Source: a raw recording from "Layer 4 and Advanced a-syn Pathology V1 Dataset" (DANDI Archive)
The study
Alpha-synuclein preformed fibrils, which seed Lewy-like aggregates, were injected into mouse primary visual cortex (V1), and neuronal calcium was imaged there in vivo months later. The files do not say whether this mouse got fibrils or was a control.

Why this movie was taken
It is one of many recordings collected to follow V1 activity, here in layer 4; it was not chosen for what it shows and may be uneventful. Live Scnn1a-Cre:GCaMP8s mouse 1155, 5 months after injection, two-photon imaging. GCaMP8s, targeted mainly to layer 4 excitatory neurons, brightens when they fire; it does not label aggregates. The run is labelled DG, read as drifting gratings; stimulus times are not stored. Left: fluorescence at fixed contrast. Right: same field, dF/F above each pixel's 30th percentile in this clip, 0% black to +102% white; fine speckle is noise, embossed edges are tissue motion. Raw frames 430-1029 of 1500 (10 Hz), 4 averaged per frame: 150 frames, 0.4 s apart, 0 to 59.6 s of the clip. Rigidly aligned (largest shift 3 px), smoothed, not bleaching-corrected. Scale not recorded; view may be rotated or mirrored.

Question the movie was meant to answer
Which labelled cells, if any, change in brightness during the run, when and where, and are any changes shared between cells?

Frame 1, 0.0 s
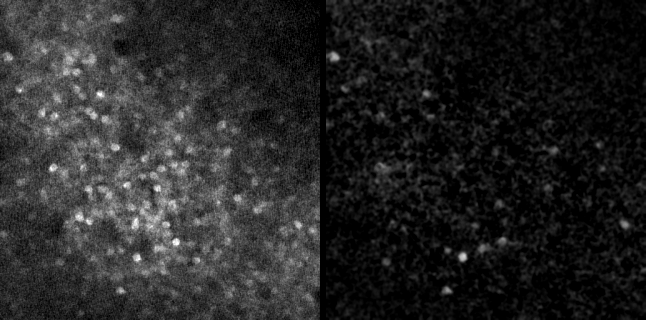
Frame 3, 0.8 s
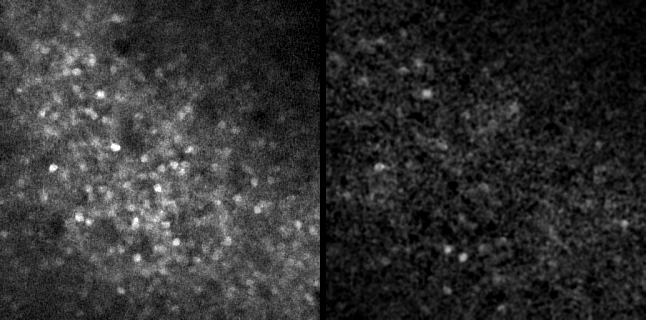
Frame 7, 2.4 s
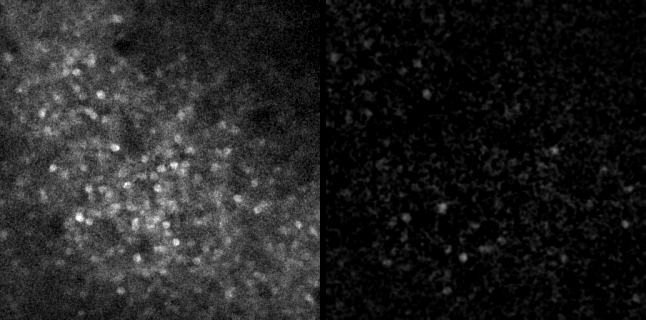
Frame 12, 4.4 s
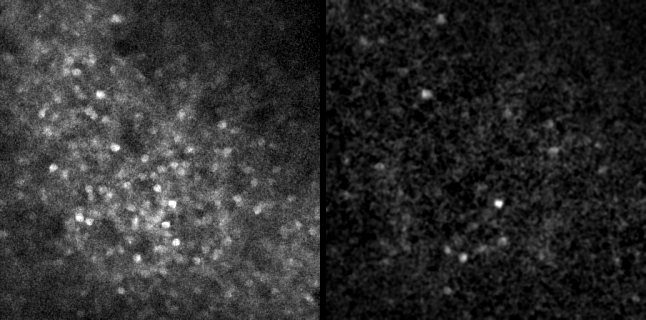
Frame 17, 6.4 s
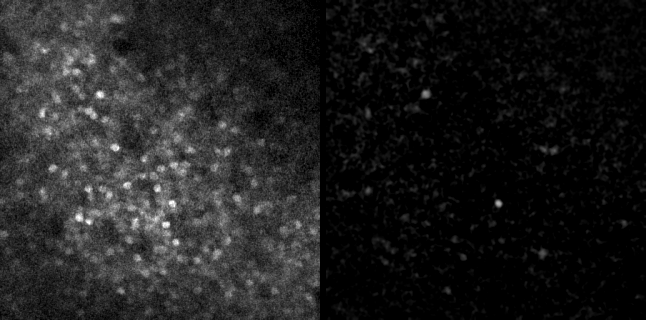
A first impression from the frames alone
Several members of the opening active set return together about 40 s later. Seen: matching positions across the sheets suggests that the upper-cluster neuron of 0-6.8 s is the one that leads from 44.0 s. The lower-cluster neuron dominant at 4.4-6.4 s is raised again at 40.8-42.4 s and 52.4 s. The lower-edge soma bright at 0-4.8 s returns at 42.4 s and at 52.4-57.6 s. A flank soma seen at 1.6-4.8 s is raised again at 37.2-46 s. The upper and lower-cluster cells are not clearly raised in the sheets between about 8 and 38 s; the lower-edge cell is faintly back by 34-36 s. The notes treated these as separate events. Inference: a loose ensemble may be re-expressed, either because a grating direction repeats or because co-tuned cells are spontaneously reactivated. With so many active cells, chance overlap is a serious rival.

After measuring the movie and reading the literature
Four neurons return, but not shown as group
Four nerve cells in mouse visual cortex that were active at the start of a one-minute recording fell silent and lit up again from about 33 to 43 seconds, but at different times, and cells active at the start were no more likely to be active later (23 of 48) than the rest (66 of 136).

The test that would settle a repeated grating cannot be run: stimulus times are not stored. Of the tests that could be run, most go against a shared return of the named cells, and one population test goes the other way.

What is seen: 4 of 4 named neurons were active in the first 7 s, flat at 10-30 s and active again from about 33-43 s, at roughly 72-110 per cent of their opening size. The tissue stayed in place: shifts within about 0.25 px and stable background structure. The bright lower soma at 50-54 s is a neighbour of the early one. Averaging four raw frames and smoothing lengthen events slightly but cannot create a 20-30 s silence and return; display clipping flattens the upper cell; and the one-minute excerpt of a 150 s run means a repeating cycle is seen at most about once.

What is tested: being active in the opening does not predict later activity: 23 of 48 opening cells and 66 of 136 others were active after 36 s. Ten cells follow the on-quiet-late course against 7.4 in a bout shuffle without wraparound (p 0.19), and the four first returns are no tighter than chance (p 0.19). A replay of half the opening cells at 40-46 s would have been detected; less than a third would be missed.

What goes against this reading: activity onsets in the first 7 s resemble those 44 s later across 184 cells (r 0.135, p<0.0005), but equally without the named four and not in a strict set of 85 cells (p 0.52). Onset similarity over the whole clip peaks at 32 s, level similarity is raised at 30-36 s lags, and a weak resemblance appears at 52-60 s. Similar peaks occur in the spontaneous movie, and the shift nulls ignore correlation between cells. I therefore leave about 30 per cent for some partial population recurrence, stimulus-driven or spontaneous.

Stimulation does seem visible: a 4.0 s onset rhythm in 5 of 5 grating movies and 0 of 1 spontaneous movie. That the rhythm is the stimulus cycle is inference, and it does not show that a direction repeated.

Recurring V1 ensembles are established in layer 2/3 (PMC8376248), and most layer 4 cells respond to gratings (PMC7092962). No paper is linked to this dataset. The injection group is unknown, so nothing here bears on alpha-synuclein. Verdict: a correct sighting of four cells, an unsupported ensemble, and an ordinary explanation preferred but not proven.

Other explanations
(1) Partial recurrence of a grating-driven or co-tuned pattern, carried mostly by other cells, about 20%. For: the 44 s onset match and 32 s lag peak; a 4.0 s onset rhythm in 5 of 5 DG movies (p<0.0005) and 0 of 1 spontaneous movie (p 0.65), so stimulation probably drives some onsets. Against: the strict set loses the match; comparable lag peaks occur without gratings (rec_16238960: 36.8 s z 4.1, opening 45.6 s z 3.3); independent-shift nulls ignore cell-to-cell correlation and so exaggerate z; trial-pair matching was also positive in the spontaneous movie, and the one opening trial tested gave r -0.20 to 0.13 with late trials. Trial-lag peaks at 12 s (z 3.6) and 32 s (z 4.1) are noted. The decisive test, the stimulus log, is not stored. (2) Spontaneous reactivation of a minority ensemble, about 10%: fits the weak 52-60 s resemblance and the spontaneous movie; replays below about a third of cells are beyond sensitivity. (3) Focus or lateral drift, about 3%: background stable, neighbours behave oppositely. (4) Bleaching, splice or repeated frames, about 2%: no duplicates, and monotonic decline cannot give return. (5) Fibril pathology: untestable, injection group unknown.

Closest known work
Nearest: PMC8376248 (opened, passages): layer 2/3 visual cortex ensembles, found by coactivity against circular-shift surrogates, recurring in spontaneous and grating-evoked activity over up to 46 days. Same: repeated activity of identified V1 cells. Differs: supported groups, layer 2/3; here layer 4, one minute, and no supported group, so nothing is left as new. PMC7092962 (opened, passages): about 90% of layer 4 cells respond to gratings, so overlap is expected; no recurrence test. PMC6971207 (opened, passages): Scnn1a-Cre layer 4 responses to repeated gratings. PMC8643497 (opened, passages): PFF-seeded mice, S1 layer 2/3, raised correlations during whisking; no recurrence test. PMC11015011 (search abstract only): visual ensembles with activated and inactivated members.

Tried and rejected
Joint return of the named four: not supported. Drift: rejected. Dominant late lower cell as the early one: rejected. rec_16238950 match of 1.6 and 42.0 s (r 0.64, p 0.018): 7 cells shared between sets of 41 and 18, about 4 expected; not counted as replication. First planted replay invalid because the real late maximum was already significant; redone on a fixed window. A check early-late p 0.95 and the 17.7 returner null of a check use circular shifts that join the clip's ends; a check replaces the second with a non-wrapping null, which removes the apparent deficit. Trial-pair matching rejected as proof of repeated directions.

